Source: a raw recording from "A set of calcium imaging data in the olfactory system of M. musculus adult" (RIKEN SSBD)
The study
The authors use two-photon GCaMP imaging in living adult mice to compare activity during nasal airflow and during odors at several dilutions, at several stages of the olfactory system. This file is one recording of many and was not chosen for what it shows.

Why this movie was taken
It is an odor trial, amyl acetate 1:2000 (read from the file label), in a series that also has trials of increased nasal airflow. The target is olfactory bulb glomeruli, probably mitral/tufted cell dendrites (inferred); the GCaMP variant is not recorded. Artificial sniffing, one cycle per 0.6 s, is inferred. Both panels show the same 441 x 24 µm strip. Top: GCaMP fluorescence in gray, lightly smoothed. Bottom: dF/F against the mean of 36-41 s, blurred by 4 µm: black no change, red +30%, yellow +80%, white +150% or more, blue -25%, cyan -50%. Detector offset was not subtracted, and motion and bleaching were not corrected. Each of 275 frames averages 3 scans, 0.102 s apart, covering 36.0 to 63.9 s of a 70 s recording. Stimulus times are not recorded; onset near 43 s is an estimate from sampled trials of the series, and the end is unknown.

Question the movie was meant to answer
Does fluorescence in this strip change around the estimated odor time, and if so where, in which direction, for how long, and with any rhythm matching the sniff cycle?

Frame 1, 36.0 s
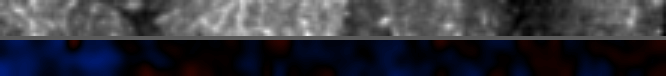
The strip crosses the glomerular layer of the olfactory bulb, where axons of sensory neurons sharing one odorant receptor converge on mitral and tufted cell dendrites. Their neuropil probably forms the bright patches, each tens of micrometres to over 100 µm wide, as expected for mouse glomeruli. The dark gaps between them are probably vessels or interglomerular tissue with little GCaMP.

Inhaled odorant normally makes the sensory axons release glutamate, and calcium enters the depolarized dendrites, so GCaMP brightens. Periglomerular and short-axon cells inhibit the same circuit, so some glomeruli can instead fall below resting activity. In other work, airflow alone also drives some glomeruli, since sensory neurons can respond to mechanical force, and activity can follow each inhalation. Dilute amyl acetate will test which glomeruli here are excited, suppressed or indifferent, and whether they keep the sniff rhythm.

The circuit is now at rest, about 7 s before the estimated odor. Most of the strip lies close to its baseline mean, with small scattered deviations. The end glomerulus beyond the narrow dark gap is the exception, dipping modestly and fairly uniformly across its neuropil. That coherence suggests shared input, perhaps a trough between inhalations, but one frame cannot exclude tissue motion or slow drift.

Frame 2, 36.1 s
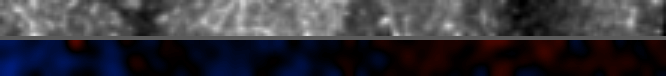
The circuit is still at rest, and no glomerulus shows a clear response over this tenth of a second. The end glomerulus stays modestly below its baseline, so its dip is not single-frame noise. GCaMP signals usually take longer than 0.1 s to decay, so a real calcium trough should persist like this, but so would slow drift.

The large neighbouring glomerulus also sits slightly low, while the tissue beyond the central gap is now faintly above baseline. These glomeruli could be at different phases of an airflow-driven cycle, since different receptor inputs can have different latencies. That is only a guess: one frame step spans about a sixth of the inferred 0.6 s sniff. Part of the faint rise also lies over the dark, GCaMP-poor gap, where few photons make dF/F noisy, so it is weak evidence for dendritic calcium entry. A rhythm would have to repeat over several cycles.

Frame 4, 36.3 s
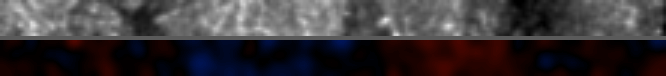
The end glomerulus returns to its baseline mean within about 0.2 s, with most of the recovery in the last tenth of a second, while its large neighbour stays slightly low. That is too fast for bleaching or slow drift, so those explanations for the end glomerulus's dip are weakened. A small calcium entry into its dendrites could do this, since GCaMP rises faster than it decays, but slight axial tissue motion could too.

The glomerular tissue beyond the central gap now sits modestly and fairly evenly above baseline. This rise has held for two frames and lies over the neuropil, while the GCaMP-poor gap beside it has fallen back to patchy noise, so it is better evidence of a shared dendritic signal than the earlier faint rise. Neighbouring glomeruli thus differ in timing before the estimated odor, as separate receptor inputs driven by airflow might, but less than one inferred sniff has passed, so no rhythm can be claimed.

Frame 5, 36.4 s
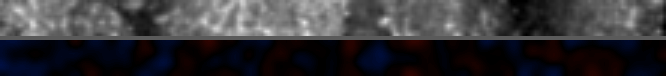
The glomeruli are back near rest, with no sustained response. The tissue beyond the central gap loses its even rise within one frame, falling from about 5% above its baseline to near its mean. The loss runs across the whole neuropil and is roughly three times the frame-to-frame scatter, so it is unlikely to be noise. Complete calcium clearance and GCaMP unbinding usually take longer than 0.1 s, but a small dip in a tonic signal does not require either to finish. A brief pulse of shared dendritic calcium therefore remains plausible, and slight axial tissue motion is the main alternative.

The large glomerulus climbs from slightly low to about its baseline mean over the same interval. Because the two moved in opposite directions, a uniform change in laser power cannot explain both. Bright neuropil spots stay in place, which argues against sideways movement but not a small change in depth. The outer part of the end glomerulus dips slightly again, so its recovery did not fully hold. These swings set the resting variability that an odor response must exceed and outlast.

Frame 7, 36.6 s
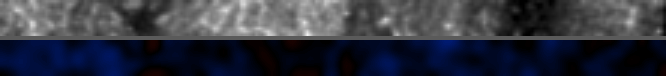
The glomeruli remain at rest, but most of the strip slips modestly below its baseline mean, largely within the first tenth of a second, and stays there. The end glomerulus dips again by about 6% across its neuropil, and the tissue beyond the central gap falls to about 4% below its mean. The large glomerulus changes least, staying close to its mean.

The end glomerulus was also low at 36.0 s and had recovered by 36.3 s, so its two dips are about one inferred sniff apart. Airflow-driven sensory input that lapses between inhalations could produce this, but a single repeat cannot establish a rhythm.

The far glomerulus also slips by about 2%, and a GCaMP-poor gap follows in the last frame, so a small depth shift or a drop in excitation light may contribute a common part. The decline is two to three times deeper in the end glomerulus and the tissue beyond the gap, however, so reduced calcium in their dendrites is the likelier main cause. Nothing here marks glomerulus-specific inhibition.

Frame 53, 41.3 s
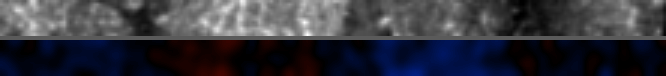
The glomeruli have no lasting response yet, but before the estimated odor three territories pulse regularly. Since 36.6 s the end glomerulus has peaked eight times, about 0.60 s apart, which matches the inferred sniff. Its swing is about 5% either side of the mean, and the tissue beyond the central gap swings about 4% in step with it. The large glomerulus swings 2-3% at the same period but peaks about 0.2 s later. The far glomerulus barely pulses at all. The latest cycle shows the pattern: the end glomerulus peaks at 41.0-41.1 s, and the large one is high at 40.7 s, sinks, and is high again at 41.2-41.3 s.

Airflow-timed sensory input to the dendrites is the likeliest source, with the large glomerulus receiving its input later or through slower inhibition. In other work, inhalation-linked glutamate transients differ in onset latency between glomeruli (PMC8059884).

The different phases rule out a common light fluctuation. Each territory pulses with nearly one phase throughout and the phase shifts at its border, while sideways movement is only about 0.1 µm. Cyclic depth movement could contribute but is unlikely to be the main cause. The match to a 0.6 s sniff supports locking, although no sniff signal was recorded.

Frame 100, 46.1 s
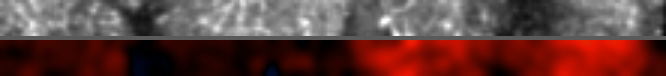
Amyl acetate has switched on two neighbouring glomerular territories. The far glomerulus begins to rise at 43.1 s and gains over a third of its baseline fluorescence within about 0.2 s. The tissue beyond the central gap follows 0.2-0.3 s later. The far glomerulus peaks near 44.0 s at about +55%, with its brightest part at +80 to +90%, and its neighbour peaks at about +40% near 44.7 s. Their neuropil keeps its pattern and the rise stops sharply at the large glomerulus, so dendritic calcium entry driven by odor-sensitive receptor input is much likelier than motion or a light change.

Both then decline, to sniff averages of about +32% and +22% by 46 s, so the drive is already weakening. A pulse about 0.6 s apart rides on the decline, with the far glomerulus leading by about 0.1 s, as when it peaks at 45.8 s and its neighbour at 45.9 s. Probably each inhalation renews glutamate release before calcium and GCaMP recover.

The end glomerulus rises only slightly, averaging about 5% above baseline since 44 s, which suggests weak excitation if it is not drift. The large glomerulus has no sustained change. It dips slightly near its neighbours' peak, but no more than before the odor, so lateral inhibition remains a guess.

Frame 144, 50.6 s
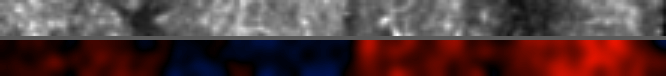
The two odor-excited territories stay on but decline, and both pulse at every inferred sniff. The far glomerulus falls from sniff averages of about +32% to just under +20%, and its neighbour beyond the central gap from about +22% to +10-15%. Receptor adaptation, reduced transmitter release, growing local inhibition or falling odor concentration could each do this. In other work, habituation to prolonged odor mainly reflected reduced peripheral input (PMC4585128).

Pulses recur about every 0.6 s through the whole interval, and the far glomerulus leads its neighbour by close to 0.1 s in nearly every cycle. That consistent order strengthens the case for inhalation-timed input with different latencies. Between pulses the neighbour falls to about +8%, and once almost to baseline, at 50.4-50.5 s after one weak pulse, before rising again. The far glomerulus stays at least 11% above rest even then, so its dendrites probably keep more sustained drive.

The end glomerulus remains about 4-5% above baseline on average and dips at 50.3-50.4 s while the large one rises, preserving their pre-odor opposition. The large glomerulus is low for much of the latest cycle, but too slightly to establish inhibition.

A narrow rim beside the central gap holds about +16% without declining and carries only a weak pulse, about a third of its neighbour's. It may hold separate, slower processes.

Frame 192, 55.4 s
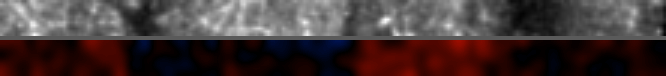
The odor response holds a lower, pulsing level and then begins to end. From 50.6 to about 54.9 s both territories stay nearly steady, so most of the earlier decline is over. The far glomerulus swings between about +10% and +20%, and its neighbour beyond the central gap between about +7% and +21%, once per 0.6 s, with the far one still leading by about 0.1 s. Each inhalation probably still renews glutamate release in both, and the neighbour's weak pulse near 50 s was not the start of steady adaptation.

After a last full pulse at 54.9 s, the far glomerulus does not pulse again. It sinks smoothly from about +19% to near +2% by 55.4 s, with a time constant of about 0.3 s, as expected if drive stops and calcium is cleared from its dendrites. Odor removal is the simplest cause. Its neighbour falls just as quickly to about +4% at 55.3 s and then makes one small rise to about +10%, nearer the size of a resting pulse riding on the tail of the response.

The end glomerulus had returned to baseline by 52-53 s with a weaker rhythm than before the odor, and ends modestly high while the large one stays near its mean. The rim beside the central gap stays about 10% above rest through its neighbour's trough, so it decays more slowly.

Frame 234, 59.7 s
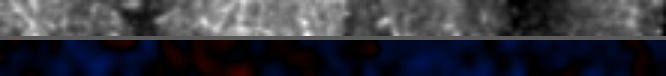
The odor response has ended. The far glomerulus reaches rest by about 55.6 s and the tissue beyond the central gap by about 55.8 s, and neither rises clearly above its resting swings again. Their dendrites have probably lost odor-driven glutamate input while calcium was cleared. Odor removal is the simplest cause, since both stopped together, although complete adaptation is possible. The slow rim beside the gap decays over nearly 2 s and loses its elevation by about 57 s.

The resting rhythm carries on. The tissue beyond the gap again swings about 4% every 0.6 s in step with the end glomerulus, the large glomerulus lags by about 0.2 s, and the far glomerulus is flat. In the latest cycle, the end glomerulus and the tissue beyond the gap dip together at 59.2-59.4 s and recover by 59.5-59.6 s, while part of the large glomerulus is high first and low later. Airflow-timed input therefore probably persists without odor, though depth movement could contribute.

From 57 s the end glomerulus averages about 5% below baseline and the tissue beyond the gap 2-3% below, while the large glomerulus is not low. Uniform bleaching cannot explain that difference, so post-odor inhibition or local drift is more likely.

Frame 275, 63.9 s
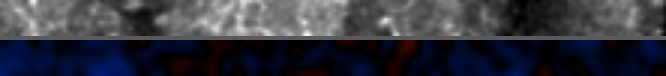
The circuit stays free of the odor response, but its glomeruli still fluctuate in opposition. The large glomerulus begins rising at 63.3 s, peaks modestly at 63.4-63.5 s and returns to near baseline by 63.7-63.8 s. Over the same period the end glomerulus falls below baseline, staying low through 63.7 s before partly recovering, and the tissue beyond the central gap dips at 63.4-63.6 s. The far glomerulus barely changes.

The large glomerulus's rise stops at its own borders while the neuropil pattern holds, so calcium entry from airflow-timed input, arriving at a different phase from its neighbours', is plausible. Inhibition could deepen their troughs, but cyclic depth movement remains possible. The end glomerulus finishes slightly low, perhaps from bleaching or drift, though the large one's return to baseline argues against uniform bleaching.

Overall, amyl acetate probably added a transient excitation in two territories to a rhythm that existed before it and outlasted it.

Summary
In these glomeruli, odor-driven glutamate release probably raises calcium in mitral/tufted dendrites, while airflow-timed input and local inhibition modulate it. From the first seconds, well before the odor, the end glomerulus and the tissue beyond the central gap pulse together by 4-5% every 0.60 s. The large glomerulus pulses by 2-3% about 0.2 s later, and the far glomerulus is almost flat.

The far glomerulus switches on at 43.1 s, and its neighbour beyond the central gap 0.2-0.3 s later. The far one peaks at about +55% near 44.0 s (its brightest part at +80 to +90%), the neighbour at about +40% near 44.7 s. Both decline over several seconds to a pulsing level averaging about +15%, held from about 51 to 54.9 s. The end glomerulus is raised by only about 5% until 51 s, and the large one shows no sustained change.

After a last pulse at 54.9 s both responses decay with a time constant near 0.3 s and reach rest by 55.6-55.8 s. A rim beside the central gap, which had held near +16%, takes until about 57 s. The resting rhythm continues to 63.9 s.

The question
Yes. Fluorescence rises in the far glomerulus and the tissue beyond the central gap for about 12 s, from 43.1-43.4 to about 55 s, with a weak and uncertain rise in the end glomerulus. The onset agrees with the estimate, but that estimate came from similar signals, so it is not independent and odor-locking stays inferred. Percentages are probably underestimates, because detector offset remains in the baseline.

No territory is suppressed during the odor. Afterwards the end glomerulus averages about 5-6% below baseline and the tissue beyond the gap 2-4% below, while the large one is not low. That rules out uniform bleaching but not local drift.

The rhythm matches the inferred sniff: about 1.66 Hz (0.60 s) before, during and after the odor, and the same in the companion airflow trial. Sniffing was not recorded. Sideways motion is about 0.1 µm, and phase is uniform within territories but shifts at their borders, so movement is unlikely to be the main source.

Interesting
1. The far glomerulus pulses only while odor is present, whereas the others pulse without it. In the companion airflow trial the tissue beyond the central gap rises most (peaks near +65%), the end glomerulus reaches about +25%, the far one only about +17%, and the large one barely changes. The far glomerulus therefore favours the odor, the end one airflow, and the tissue beyond the gap answers both. In other work airflow drives about half of all glomeruli (PMC13116878). Moderately sure, because each condition is one trial and a change in airflow with odor delivery is not excluded. Test: a blank trial with the odor valve switched, plus recorded sniff pressure.

2. During odor the far glomerulus leads its neighbour by about 0.1 s in nearly every cycle. A fixed order within the sniff could carry odor information, and inhalation-linked glutamate latencies do differ between glomeruli elsewhere (PMC8059884). Sure of the lead, unsure whether it arises in the nose or the bulb. Test: image sensory axon terminals in the same glomeruli.

3. The sustained component falls by more than half while the pulses persist, and the rim neither declines with it nor stops as quickly. Receptor adaptation, presynaptic inhibition or falling odor concentration could remove the plateau. Habituation in other work was mainly peripheral (PMC4585128). Sure of the decay, unsure of the cause. Test: measure odor with a photoionization detector and block GABA-B receptors.

4. The large glomerulus lags the end glomerulus by about 0.2 s before, during and after odor, and in the airflow trial. Input latency or lateral inhibition could produce this; depth movement is a weaker alternative. Moderately sure. Test: change the sniff rate, then stop nasal airflow while breathing and pulse continue.

